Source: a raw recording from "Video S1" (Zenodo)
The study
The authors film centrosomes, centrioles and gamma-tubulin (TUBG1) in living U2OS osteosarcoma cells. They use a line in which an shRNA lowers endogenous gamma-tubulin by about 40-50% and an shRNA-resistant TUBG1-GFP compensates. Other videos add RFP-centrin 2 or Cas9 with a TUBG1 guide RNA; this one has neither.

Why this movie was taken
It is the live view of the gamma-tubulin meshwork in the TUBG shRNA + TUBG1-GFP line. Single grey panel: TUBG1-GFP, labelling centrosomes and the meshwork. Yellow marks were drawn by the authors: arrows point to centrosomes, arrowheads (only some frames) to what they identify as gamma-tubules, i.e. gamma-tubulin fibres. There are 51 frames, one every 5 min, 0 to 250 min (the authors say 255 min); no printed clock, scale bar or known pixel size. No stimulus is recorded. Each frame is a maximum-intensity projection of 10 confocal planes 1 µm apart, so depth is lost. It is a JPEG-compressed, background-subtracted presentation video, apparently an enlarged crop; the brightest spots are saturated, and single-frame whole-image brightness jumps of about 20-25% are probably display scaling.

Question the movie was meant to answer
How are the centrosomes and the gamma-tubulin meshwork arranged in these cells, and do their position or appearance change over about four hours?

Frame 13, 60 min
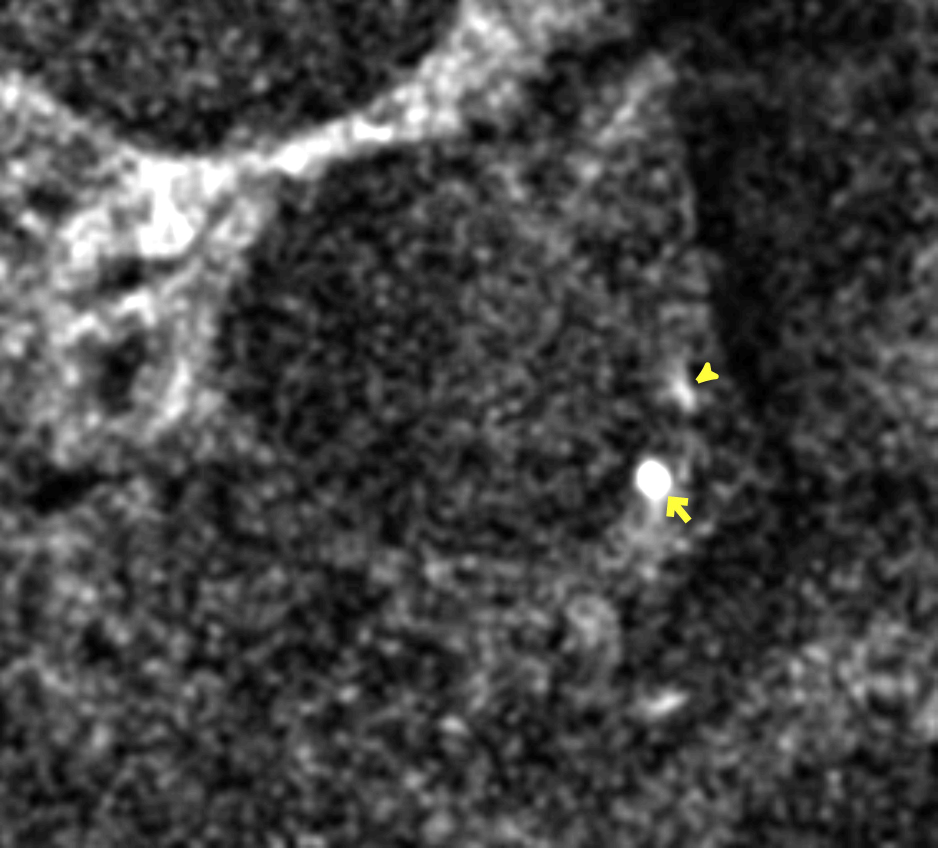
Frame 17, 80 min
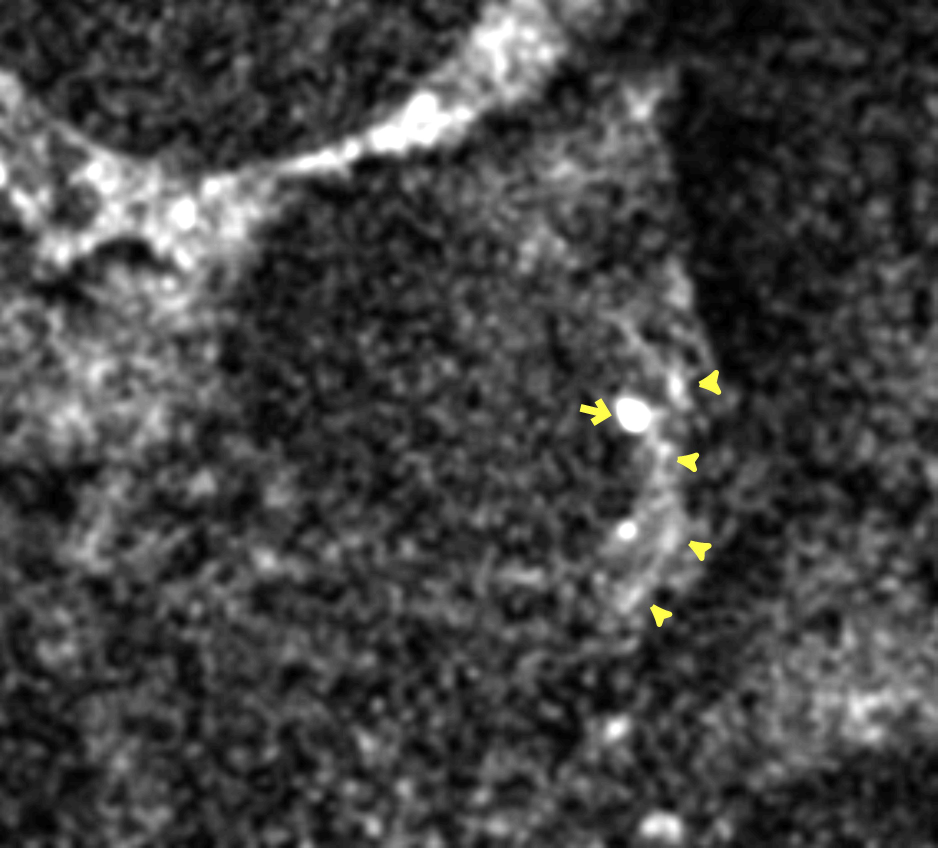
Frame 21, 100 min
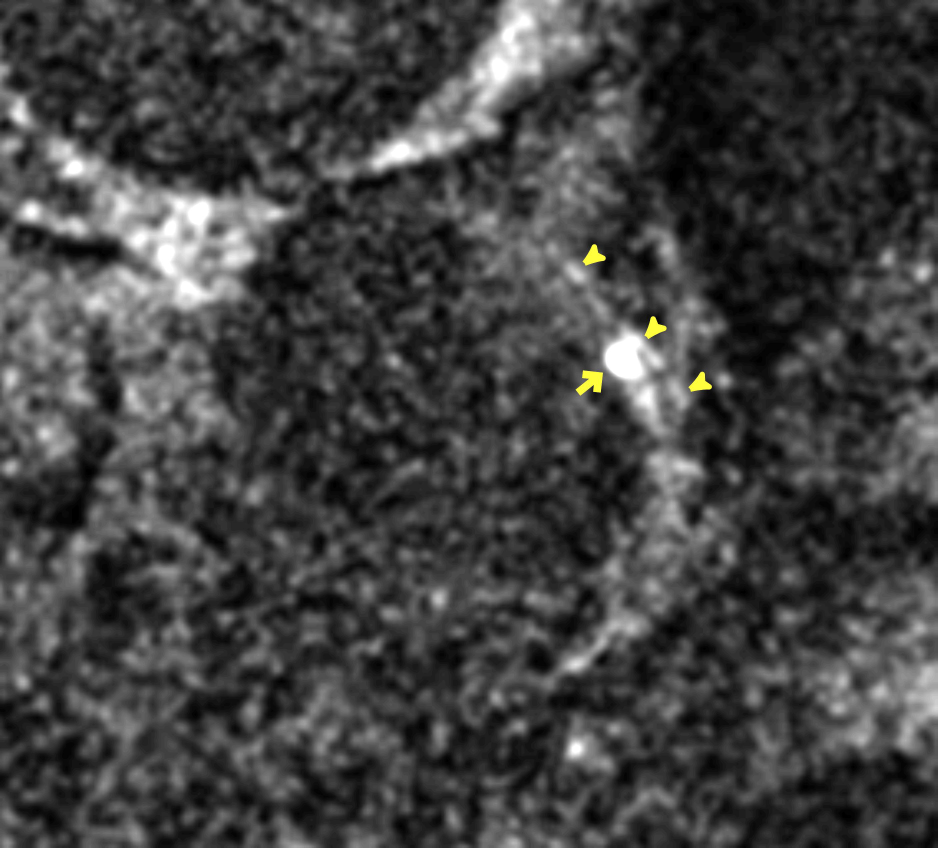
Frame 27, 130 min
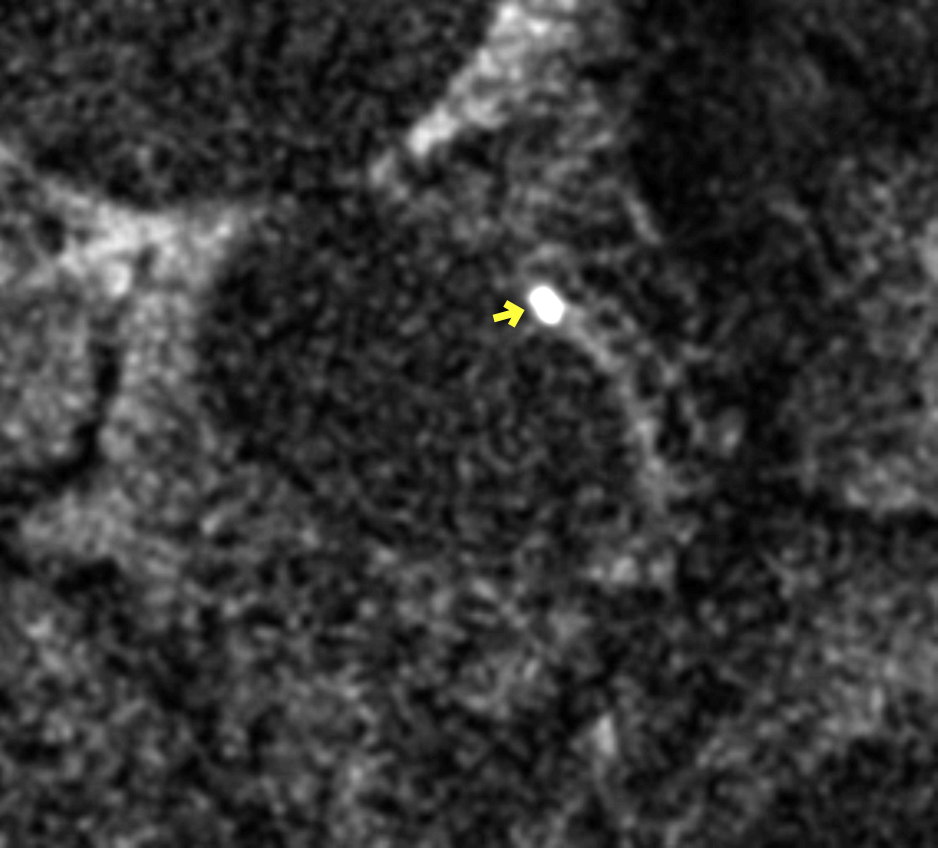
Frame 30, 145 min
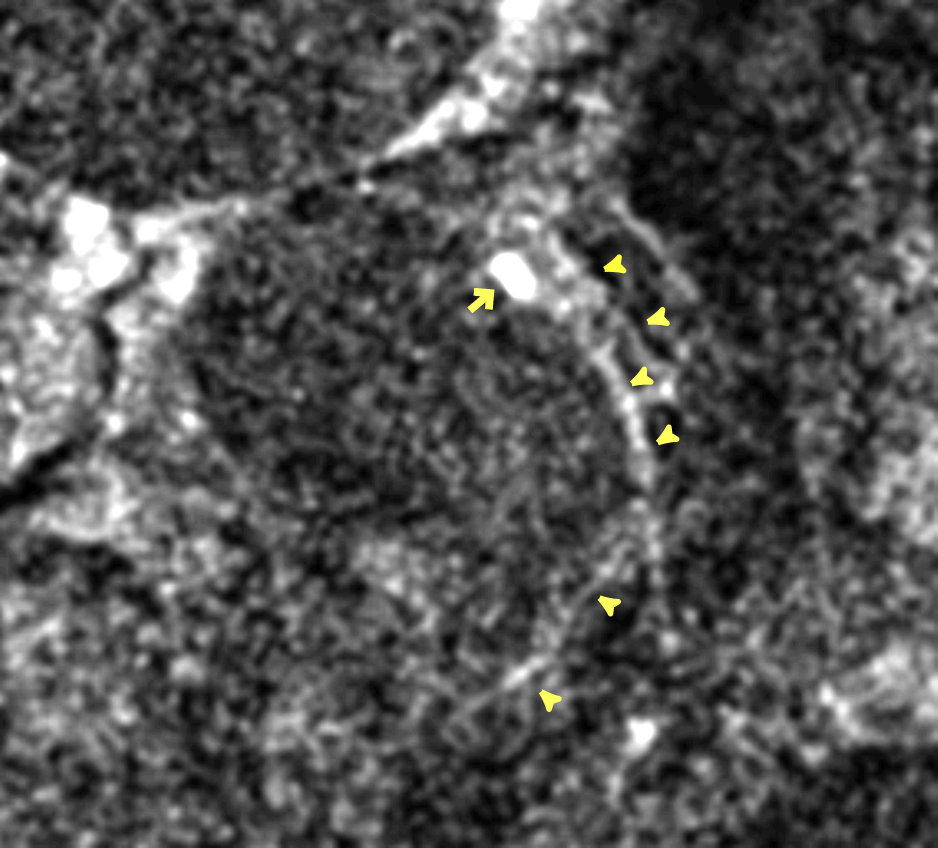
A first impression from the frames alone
Two nuclei close together before the centrosome enters the interface and stalls there. Seen: the broad cytoplasmic bridge between the nuclei at 0 min thins to a thread by 90-120 min and is nearly lost in places at 155 min. The neighbouring nucleus has meanwhile advanced toward the central one. The centrosome then enters this interface, and from about 190 to 235 min its path bends back in the direction in which the neighbouring nucleus is moving before it slows and reverses. Inference: the late leg may be partly imposed by nuclear crowding, with the centrosome carried or wedged at the interface, instead of continuing its earlier self-directed travel. The order of events makes this testable: closure comes before arrival.

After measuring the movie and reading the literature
Centrosome stops between two nuclei after gap closes
In one filmed cell a neighbouring nucleus closed the gap beside the cell's own nucleus, and the centrosome, after circling its nucleus steadily, slid into that narrow space and stopped about 25 minutes later, but nothing in the film shows that the neighbour stopped it.

Nothing here shows that the neighbour's nucleus halts the centrosome. The tests that would decide it (isolated cells, raw z-planes, perturbation) could not be run, no second movie could be opened, and there is one event. Two pauses occur in the film; only one of the two is at the neighbour.

The sequence itself is real. A bright cytoplasmic band between the nuclei thins from about 110 px to nothing measurable near x=320 by 90-105 min, over a range of thresholds, as the neighbour's nuclear edge advances about 135 px. Closure is intermittent, with a strand returning at 165-180 min. A dark line below the band suggests that much of it is the neighbour's cytoplasm (inference).

The centrosome travels along the rim of its own nucleus at about 4-5 degrees per frame with no trend as the neighbour comes from about 400 to 10 px. It reaches the neighbour's edge at about 195-200 min. Its angular motion stops at about 220 min (95% range 210-225 min), inside the narrow region. My first draft put slowing right at contact; that came from smoothing.

Evidence against obstruction is as follows. The centrosome kept moving for 15-30 min after contact, through columns that had been dim before. It had been equally still at 0-40 min with the neighbour over 500 px away. Steps of centrosome and neighbour are not more strongly correlated after contact than before, and one reversal step coincides with a jump of the neighbour region. Its resting angle is 15-25 degrees from the short nuclear axis, a known prophase cue in other cells.

For partial carriage, the interface shift is 14-31 px in three windows but near zero (-2 and 5 px) in two others. Rim curvature and outline rotation do not account for the path.

The record could create part of this. Maximum projection of ten 1 µm planes makes nuclei at different heights look touching and hides whether the centrosome passes above or below; display scaling alters absolute brightness, though normalised width and contour gap agree; saturation distorts edges near the spot, handled by masking. Compression, the crop and arrow masking limit gaps below about 15 px.

The source paper, the nearest opened, reports motion around the nuclear envelope but not the neighbour, closure or halt. What remains as new is a description of one centrosome pausing in a closing internuclear space. An ordinary pause is the more likely explanation.

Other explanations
(a) Ordinary stop-go motility coinciding with the narrow space: about 0.45. For: the pause at 0-40 min far from the neighbour; motion continued 15-30 min after contact and through previously dim columns. Against: the second pause falls inside the narrow zone.
(b) Intrinsic resting position such as the short nuclear axis: about 0.15. Short axis 84° at frame 49, centrosome 99-108°, 15-25° off. Known for prophase centrosomes in RPE-1, not interphase.
(c) Shared drift or jitter for the reversal: plausible. Centrosome and neighbour y-steps correlate after contact (r=0.61, p=0.03, n=13) but as strongly before (r=0.69, p=0.002, n=17); x-steps r=0.26, p=0.38 after and 0.57, p=0.03 before. The +18 px step at 47→48 coincides with a +17 px neighbour-region step.
(d) Curved nuclear rim: not enough; the frame-39 rim is nearly flat there (y 206-214).
(e) Nuclear rotation: about +31° of axis turn against about 93° of centrosome turn over frames 21-49, so at most a third. The outline cannot exclude rotation of the contents.
(f) Projection: the centrosome may lie above or below the nuclei, so obstruction need not apply. Not testable.

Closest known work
Nearest opened: PMC10488117, the source paper (main text read): same movie and perinuclear motion; lacks the neighbour's advance, the closure and the halt. What is left as new is only that one-cell sequence.
PMC13582872 (passages read): same laboratory; U2OS centrosomes near the nuclear envelope, in a stable state 46.9% of the time at sub-µm scale, so pauses near the envelope are ordinary; no neighbour.
PMC10791920 (passages read): nuclear cue positions prophase centrosomes on the short axis; different stage, no crowding.
PMC9179490 (passages read): Dictyostelium centrosome-nucleus axis in confinement; no neighbouring nuclei.
PMC12024656 (passages read): centrosome deformation and fracture in migrating cells; interacting cells generally excluded.
PMC10911390 (abstract from search only): aster positioning in Drosophila explants; syncytial.
Eight searches gave no report of an interphase centrosome halted or carried by a neighbouring nucleus; openly licensed titles and abstracts only.

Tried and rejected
A first registration run failed on a library option; FFT cross-correlation replaced it. Contour distance to the neighbour near the centrosome could be pulled by the saturated spot, so it was redone with those points masked and four radius choices; contact time held. The smoothed-rate timing of the slowdown was replaced by a change-point on raw steps. A hard-barrier reading was dropped because the centrosome passed formerly dim columns. Step coupling was rejected as evidence of pushing: no stronger after contact. Midline fits in frames 38-40 are unstable (interface at the centrosome column 181, 161, 221), which is why the carriage split varies.

